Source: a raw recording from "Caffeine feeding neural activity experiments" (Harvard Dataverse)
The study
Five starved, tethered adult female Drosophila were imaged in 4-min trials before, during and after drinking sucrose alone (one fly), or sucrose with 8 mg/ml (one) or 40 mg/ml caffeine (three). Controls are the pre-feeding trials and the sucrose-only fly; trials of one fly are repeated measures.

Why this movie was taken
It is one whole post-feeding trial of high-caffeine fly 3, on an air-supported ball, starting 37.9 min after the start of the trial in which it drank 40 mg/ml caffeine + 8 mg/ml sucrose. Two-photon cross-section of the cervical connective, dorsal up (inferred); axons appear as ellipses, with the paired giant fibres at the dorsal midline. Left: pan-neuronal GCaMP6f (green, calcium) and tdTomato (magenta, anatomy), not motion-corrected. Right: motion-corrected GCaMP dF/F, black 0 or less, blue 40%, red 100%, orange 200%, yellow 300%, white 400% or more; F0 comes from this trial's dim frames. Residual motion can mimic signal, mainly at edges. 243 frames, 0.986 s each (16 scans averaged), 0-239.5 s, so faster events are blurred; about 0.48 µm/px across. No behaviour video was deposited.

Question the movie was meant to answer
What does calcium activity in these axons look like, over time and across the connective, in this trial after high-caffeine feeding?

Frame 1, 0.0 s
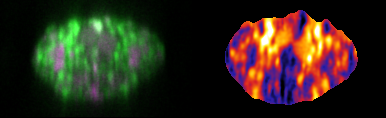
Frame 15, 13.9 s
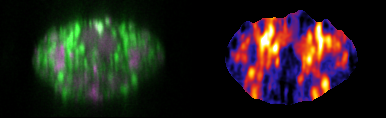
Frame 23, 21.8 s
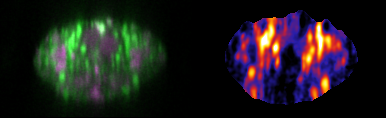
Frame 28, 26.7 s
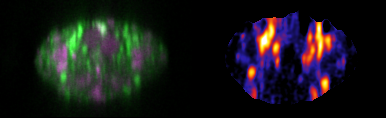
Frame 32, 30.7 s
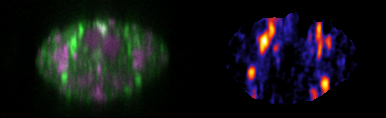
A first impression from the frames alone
Axons active later in the trial sit in the gaps of the opening state: two apparently complementary populations. Seen in frames: at 0-22 s most of the connective is strongly raised, but several places stay near or below about 40% dF/F. These are notches at the dorsal margin on both sides, a cleft at the dorsal midline, and a wedge under the giant fibres. The notches match where margin bursts appear at 47.5, 74.2, 95.0 and 103.9 s. The cleft matches the dorsal axon that fires at 122.7 and 134.6 s. The wedge contains the midline axon that fires from 73 s on. Margin bursts are first noted at 38.6 s, as the opening state ends. The giant fibres do the reverse: raised in the opening, then near rest even during the late broad rise. Inference: the opening drive may spare or inhibit one set of axons, so the trial would switch between two populations rather than between more and less of the same activity. Caveats: a high resting brightness lowers dF/F (the dorsal midline is bright in raw signal), the margin lies at the mask edge, and the match was made by eye on contact sheets. The notes do not make this comparison.

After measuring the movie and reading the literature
One apparent silent axon was a baseline effect
In one fly given a high dose of caffeine, axons that seemed to sit out a large calcium wave and switch on later did not act as one group: three of six were clearly raised during the wave, one of those looking silent because of the chosen baseline, while two spots at the upper edge really were not lifted with their neighbours.

The claim is that axons active later in this trial fill the holes of the opening state, as if the connective switched between two populations. The holes are visible in the dF/F panel, and half of the most active later pixels lie in the lowest quarter of the opening. The question is whether they are one biological group.

They are not. I returned to raw calcium fluorescence, registered on tdTomato, and compared six profiles in the opening and in the lull after it. Three were raised in the opening by every test: the dorsal axon, the bright dorsal midline profile and, more weakly, the midline axon. One, on the dorsal right, depends on how surrounding haze is removed. Two, the left and right margins, showed essentially no sustained rise.

For the dorsal axon the display explains the hole. Its rise in the opening (17.9 units) is close to its later rise (20.8). The panel matches an F0 from globally dim frames, many of them recorded while this axon was active, and does not match its own quiet level. The averaging behind F0 therefore produced this hole. For the midline axon the same effect is probable, but haze may contribute and it is more active later. The margins remain real gaps. They carry brief bilateral events instead, at least one possible event falls in the opening, and their mean level is no higher later than in the lull. They were not switched on; they may have been spared.

Nothing points to inhibition: 31 of 8,365 pixels fall below quiet, almost all at the edge, while the same test finds dips after the wave. Some measurements go the other way. Relative to its own baseline, later-active tissue rises less in the opening with every reference tried (correlation -0.19 to -0.48), and is almost never among the strongest responders. The absolute correlation is near zero with three references and -0.38 with one that includes the openers' decay. Uneven recruitment is thus likely; a switch is not.

The source paper already describes waves after this dose, with giant fibres last and sustained; they rise and then rest here too. That the opening is such a wave is inferred. Separate axon sets for separate behaviours are known, and margin and dorsal signals fluctuated before feeding. None of four other movies has a wave, and no behaviour was recorded, so cause and repeatability are untested. What is left is possible sparing of two profiles in one trial.

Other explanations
1. Switch between two complementary populations, one inhibited by the opening. Against: 3 of 6 profiles raised; no drop below quiet; absolute pixel correlation about 0 with three of four references; margins not more active on average later. For: dF/F correlations stay negative with all four references (-0.19 to -0.48); top later pixels are almost never (0-2%) in the top relative opening quartile; one absolute correlation is -0.38, with a reference that still contains the decaying openers. Relative rise in top later pixels at 12-25 s is 0.55 against 0.70 for the rest. About 0.05.
2. Sparing without inhibition, limited to the margins (2 of 6). For: no sustained rise, and ring-subtracted contrast is lower in the opening. Against: raised in frame 1, a weak joint event at 5.9 s, and ring subtraction over-corrects when neighbours are very bright. About 0.2.
3. Motion or mask edge. Margin bursts have dG/G 0.64-1.51 and dM/M 0.13-0.24, so mostly green, but red change is not zero. About 0.05 as main cause.
4. Haze from bright neighbours. May explain part of the midline rise and dorsal right; not the dorsal axon or bright dorsal profile.

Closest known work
PMC9411199 (opened, passages): nearest; same experiment and wave, giant fibres included. Left as new: only that two marginal profiles in one trial show no sustained rise while the wave decays. PMC9605690 (opened, passages): descending axons divide by behaviour (about 60% walking, about 15% head grooming, very few resting), an ordinary reason for separate activity sets; no caffeine. PMC10076225 (abstract only): ascending neurons encode behavioural states. PMC8044138 (abstract only): spreading depression suppresses seizures in mice; loose analogue only.

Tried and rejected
My first account, that these axons were mostly already raised, was too wide: it used the lowest 10 lull frames as quiet, which inflates every rise. With plain lull means the margins drop out. Also rejected: inhibition below quiet; a lower margin event rate in the opening (few events). Not resolved: midline haze; dorsal right, whose sign depends on the ring; red rises 1.24-1.58 fold in strong openers, so green bleed-through or residual warp makes red an imperfect motion control.

